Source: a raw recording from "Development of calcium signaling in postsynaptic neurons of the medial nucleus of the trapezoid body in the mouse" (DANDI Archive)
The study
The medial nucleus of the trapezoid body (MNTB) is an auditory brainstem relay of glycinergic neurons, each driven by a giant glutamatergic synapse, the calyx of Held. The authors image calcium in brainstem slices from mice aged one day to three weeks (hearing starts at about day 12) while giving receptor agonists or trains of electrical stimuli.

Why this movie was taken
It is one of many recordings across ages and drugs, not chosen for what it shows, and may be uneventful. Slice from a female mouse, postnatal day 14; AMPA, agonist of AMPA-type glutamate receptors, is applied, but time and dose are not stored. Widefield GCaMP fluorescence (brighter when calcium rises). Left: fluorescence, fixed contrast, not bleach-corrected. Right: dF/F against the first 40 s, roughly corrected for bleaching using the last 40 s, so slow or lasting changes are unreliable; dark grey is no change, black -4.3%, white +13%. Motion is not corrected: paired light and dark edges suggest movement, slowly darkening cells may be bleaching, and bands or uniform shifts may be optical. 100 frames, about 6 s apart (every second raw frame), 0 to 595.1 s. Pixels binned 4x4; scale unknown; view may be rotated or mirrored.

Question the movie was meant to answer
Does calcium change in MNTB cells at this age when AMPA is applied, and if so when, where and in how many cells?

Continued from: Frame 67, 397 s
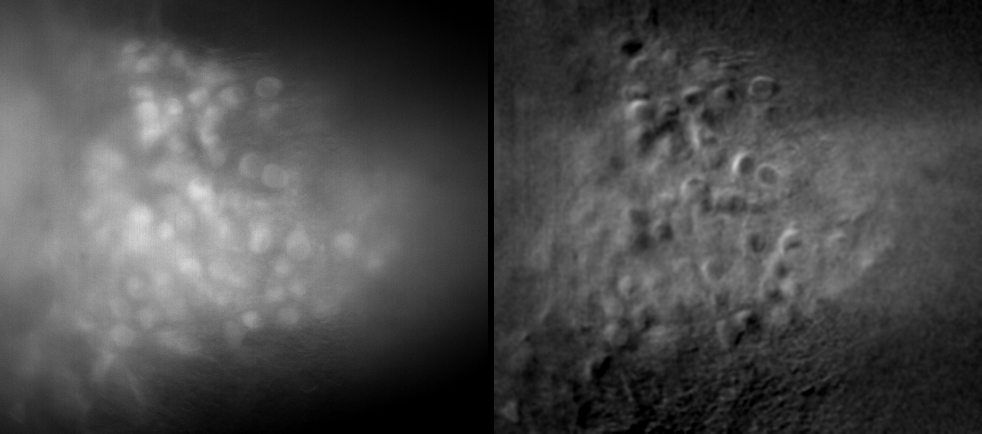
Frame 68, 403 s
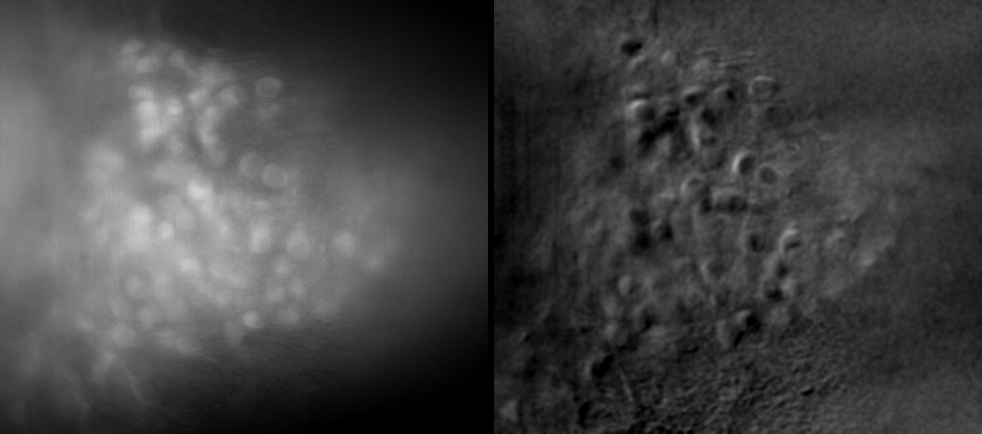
The MNTB neurons do not visibly change their calcium between 397 and 403 s. The nucleus and the tissue on one side of it dim together, but somata keep the same rims, crescents and dark neighbours, and their contrast against the local background is nearly unchanged. Calcium extrusion would lower the signal in individual raised cells, and few were left to recover. A drop shared by cells, neuropil and tissue outside the nucleus within 6 s is therefore probably optical. The lower flank that had darkened by 397 s now partly lightens while the opposite dimming spreads, which supports the earlier reading of a shifting band.

The faint patch just inside the lower-edge cell keeps its small rise with little further change. No other soma refills, so any AMPA still present is not driving a detectable new calcium load.

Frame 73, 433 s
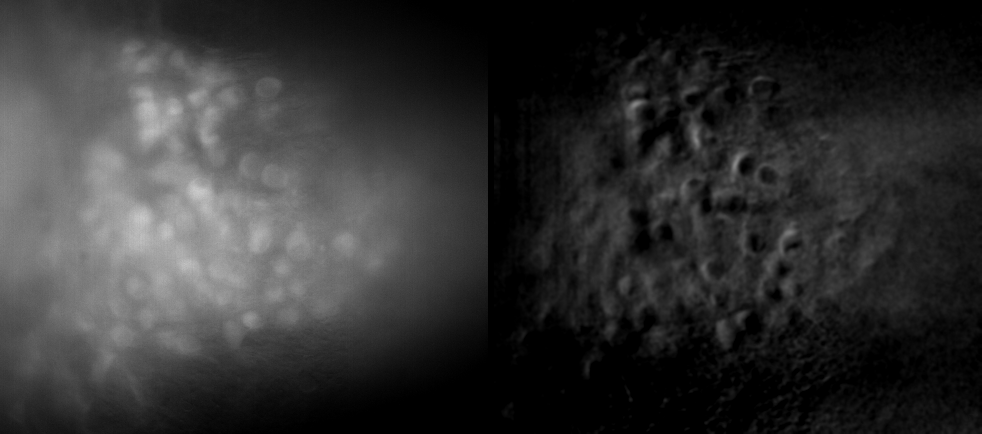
The MNTB population stays near rest from 403 to 433 s, but one soma at the nucleus's lower edge slowly fills with signal. It is barely lighter than its surroundings at 403 s, becomes clear by 421 s and is about 1.4% above them by 427 s, before the flanks darken, so the rise belongs to the cell. Its light is even across the cell body, which fits a small calcium load better than movement. One cell this late could be spontaneous, glial or a weak remnant of AMPA drive, and does not make a second response. The small patch at the lower edge seen earlier fades slightly, as slow extrusion would make it.

The cells that responded earlier keep the same rims, crescents and dark neighbours throughout, so any AMPA still present drives no detectable calcium load in them. That fits a response limited by desensitisation, potassium-current braking or loss of agonist, but does not distinguish them.

The abrupt darkening between 427 and 433 s is strongest on the two flanks, including tissue outside the nucleus, and spares a central band. Neurons extruding calcium would dim cell by cell, so this is probably optical.

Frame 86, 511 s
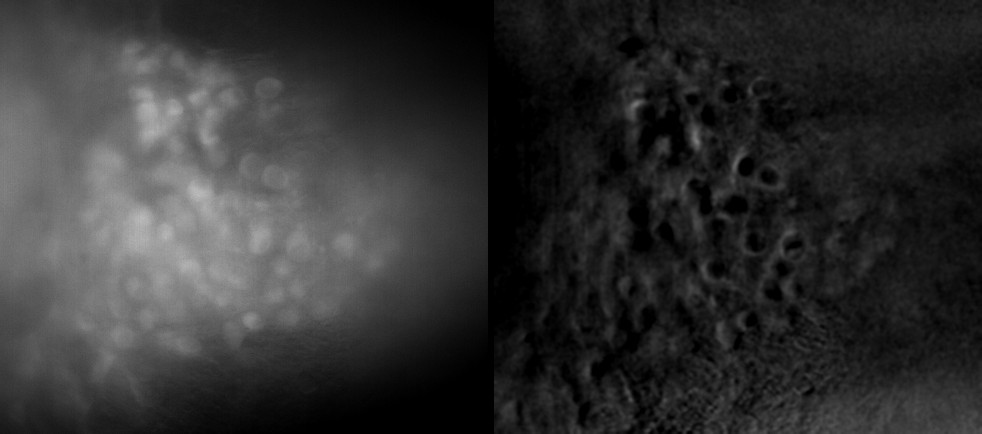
The MNTB population stays near rest from 433 to 511 s, but one neuron probably has a calcium rise of its own. A soma at the nucleus's lower edge, a little way along from the one that filled just before, begins to lighten at about 439 s and peaks at 463–469 s, some 2% above its starting level. It then fades slowly, still holding more than half of its rise at 511 s. It has no clear matching dark side, and its neighbours hardly change, so calcium entry followed by slow extrusion fits better than movement. One isolated cell this late could be spontaneous or glial, and does not show a second AMPA response.

The previously light lower-edge soma holds to about 463 s and has lost half its contrast by 499–511 s, perhaps through slow clearance or drift. Over the same period, dark centres deepen in several somata while their rims remain. Bleaching or gradual focus change is likelier than calcium falling below rest. The flanks' repeated darkening and recovery includes tissue outside the nucleus, so it remains probably optical.

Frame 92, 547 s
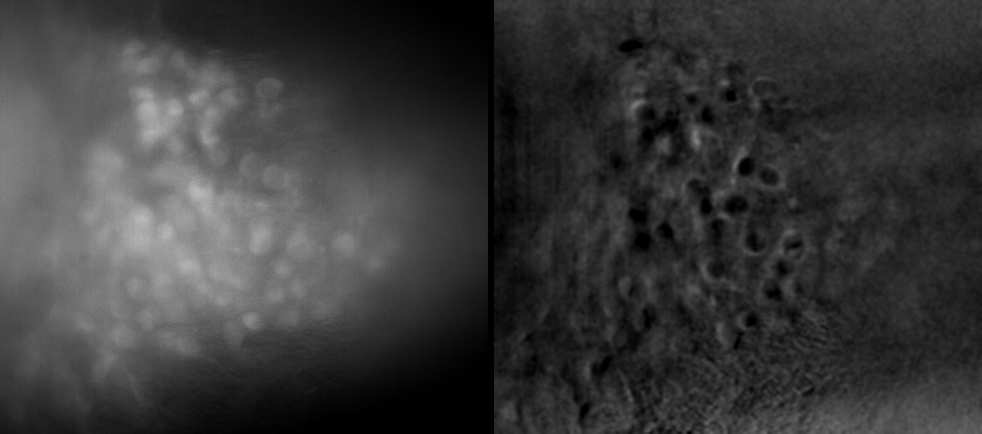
The MNTB neurons stay near rest from 511 to 547 s, with no soma filling with signal and no second round of recruitment. The whole field lightens around 529 s, and both flanks darken at 541 s and recover by 547 s. Tissue outside the nucleus takes part while individual cells keep their local contrast, so these swings are probably optical.

The lasting feature is a group of somata with dark centres, several ringed by a light rim, which hold their shape throughout. Brief calcium entry followed by extrusion would not leave such a stable pattern. Bleaching could darken the centres, and focus drift could produce both centre and rim. Slight swelling is another possibility: a larger soma would dilute its indicator and push its edge into formerly darker surroundings. Sustained AMPA-receptor current can cause swelling in other neurons, but this movie cannot separate it from drift. These dark centres therefore do not show calcium below rest.

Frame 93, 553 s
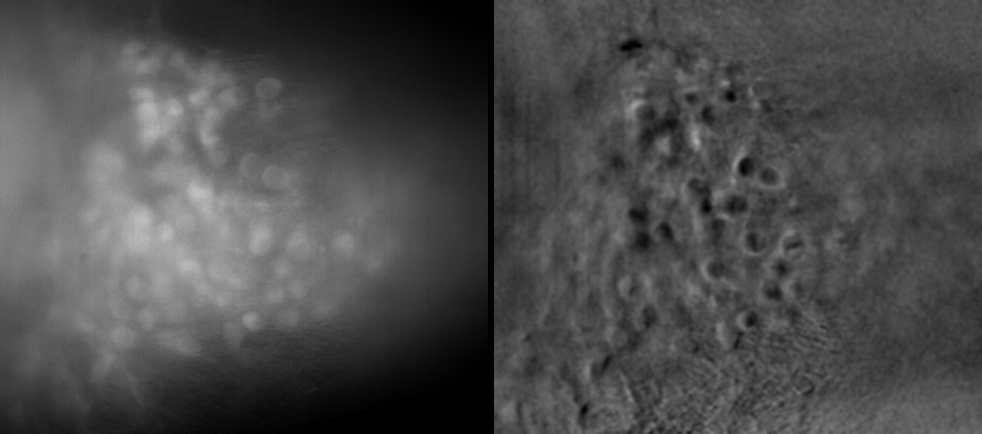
The MNTB neurons do not visibly change their calcium between 547 and 553 s. The lightening is shared by somata, neuropil and tissue outside the nucleus within one 6 s step, so it is probably optical; a late calcium response should fill particular cell bodies above their neighbours, and none does so. The field as a whole was still dark at 547 s, so the recovery I described there was only the flanks evening out with the rest.

The dark-centred somata look less black, but they lighten along with their surroundings and keep the same positions and mostly the same rims. This does not show calcium returning to those cells. A few rims become slightly more one-sided, which fits a small shift or focus change, and their persistence still fits drift, bleaching or slight swelling. Several minutes after the main response, any remaining AMPA drives no detectable new calcium load.

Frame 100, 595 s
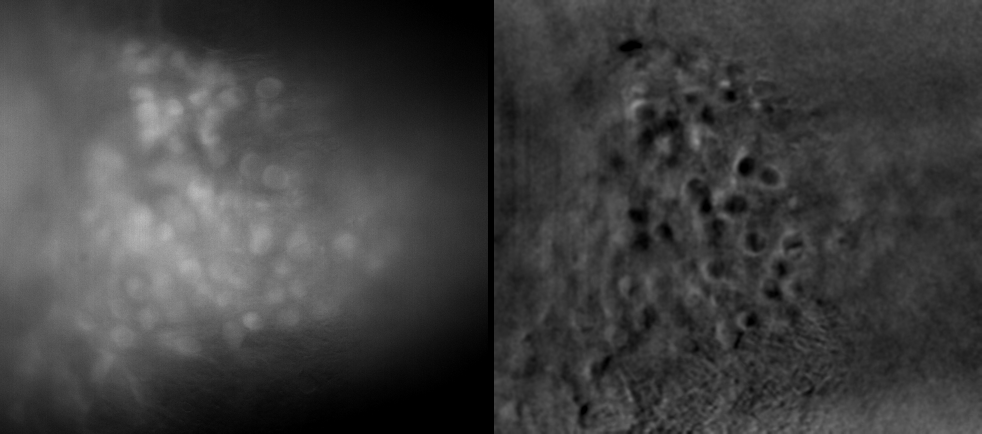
The MNTB neurons end the recording near rest, with no soma filling with signal between 553 and 595 s. The dark-centred cells keep the same rims and positions throughout, so nothing here suggests renewed calcium entry or individual cells extruding calcium. The deeper darkness at 595 s is shared with neuropil and tissue outside the nucleus and is probably optical. Because this window also sets the bleaching correction, a small lasting shift in resting calcium could be missed.

Over the whole movie, calcium probably did rise across the nucleus from about 150 s. A diffuse glow of several percent built first in the dense cluster and peaked at 204–228 s, and nearly thirty soma-sized sites, among some seventy somata that can be picked out, rose 2–5% above their surroundings. Early risers stayed up for about 30 s, many later ones for about a minute. This fits AMPA depolarising neurons unevenly, with desensitisation, potassium currents or washout ending entry. In another P14 slice given AMPA in the same study the nucleus begins to rise at nearly the same time, about 165 s, which favours the drug over spontaneous activity; a second P14 slice shows no clear response. The lasting dark centres also appear in that silent slice, so they fit bleaching or drift better than AMPA-driven swelling.

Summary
MNTB principal neurons are glycinergic relay cells. In the intact brainstem, calyx glutamate opens their AMPA receptors; depolarisation then admits calcium through voltage-gated channels, and pumps, exchangers and buffers clear it. Bath AMPA should drive the postsynaptic side directly. At 0 s the nucleus was near rest. Until about 140 s there was no shared rise, only isolated brightenings (a spot at 12–42 s, a diffuse patch at the margin at about 60–115 s and a soma from 84 s) amid slice movement. From 150 s, somata brightened one after another, and from about 160 s a diffuse glow built beneath them, first in the dense cluster, then across mid-nucleus to the far side. It peaked at 204–228 s, about 3% above its earlier level in the dense cluster, 4–5% in mid-nucleus and 2–3% on the far side, while tissue beside the nucleus hardly changed. Two adjoining neurons stayed raised from about 210 s into the 240s; other cells joined until about 250 s and one more at 277–337 s, while most recovered. AMPA probably drove this unevenly, with desensitisation, potassium currents or washout ending entry. Thereafter the nucleus was mostly quiet, apart from small, slow rises in single cells near its lower edge, the clearest filling at 403–427 s and 439–469 s. By 595 s many somata had dark centres and light rims, which do not establish calcium below rest.

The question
Probably yes. Calcium rises in MNTB cells at P14 from about 150 s, with most of it over by about 300 s. Nearly thirty soma-sized sites, of roughly seventy somata that can be picked out, rise 2–5% above their surroundings, and the diffuse glow suggests that more out-of-focus cells or neuropil take part. Early risers stay up for about 30 s, many later ones for about a minute. The best evidence is filling without a matching dark side at 150–204 s, 216–258 s and 289–313 s, which survives allowance for the slice's shift. AMPA's timing is not stored, but another P14 slice given AMPA in the same study starts to rise at about 165 s in the same way, single cells first and then the whole nucleus. A second P14 slice shows no clear rise, so the response is not universal. Spontaneous, network or glial contributions cannot be excluded, and movement, optical swings and the bleaching correction hide small or lasting changes, including whether the far side's glow truly persisted beyond 300 s.

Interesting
1. Neighbouring neurons rise out of step, later risers stay up longer than early ones, and many show no rise of their own. They could differ in AMPA receptors, potassium currents, health or drug access. The staggering is fairly sure, its cause is not. Timed repeat doses with tetrodotoxin, then an AMPA-receptor blocker, would separate direct drive from network activity; patch recordings could compare responders with non-responders.

2. The diffuse glow reaches half its height some 20–25 s later on the far side than in the dense cluster, while single somata do not follow a simple front. AMPA diffusing into the slice could set the glow and each cell's threshold the timing of its own rise; confidence is moderate for the order, low for the cause. A fluorescent dye added with the drug would show when it arrives at each place.

3. Single somata brightened outside the main episode, at 12–42 s, from 84 s, and at 403–469 s. Spontaneous firing, store release or glia could explain them; confidence is moderate that most are real calcium rises, low for their source. Longer drug-free recordings with cell-type markers, with and without tetrodotoxin or store depletion, would help.

4. The dark-centred somata with pale surrounds also form in a P14 slice of the same study without a clear response, so bleaching or focus drift is likelier than AMPA-driven swelling; confidence is moderate. Confocal stacks with a calcium-insensitive volume marker, with and without AMPA, would test this.

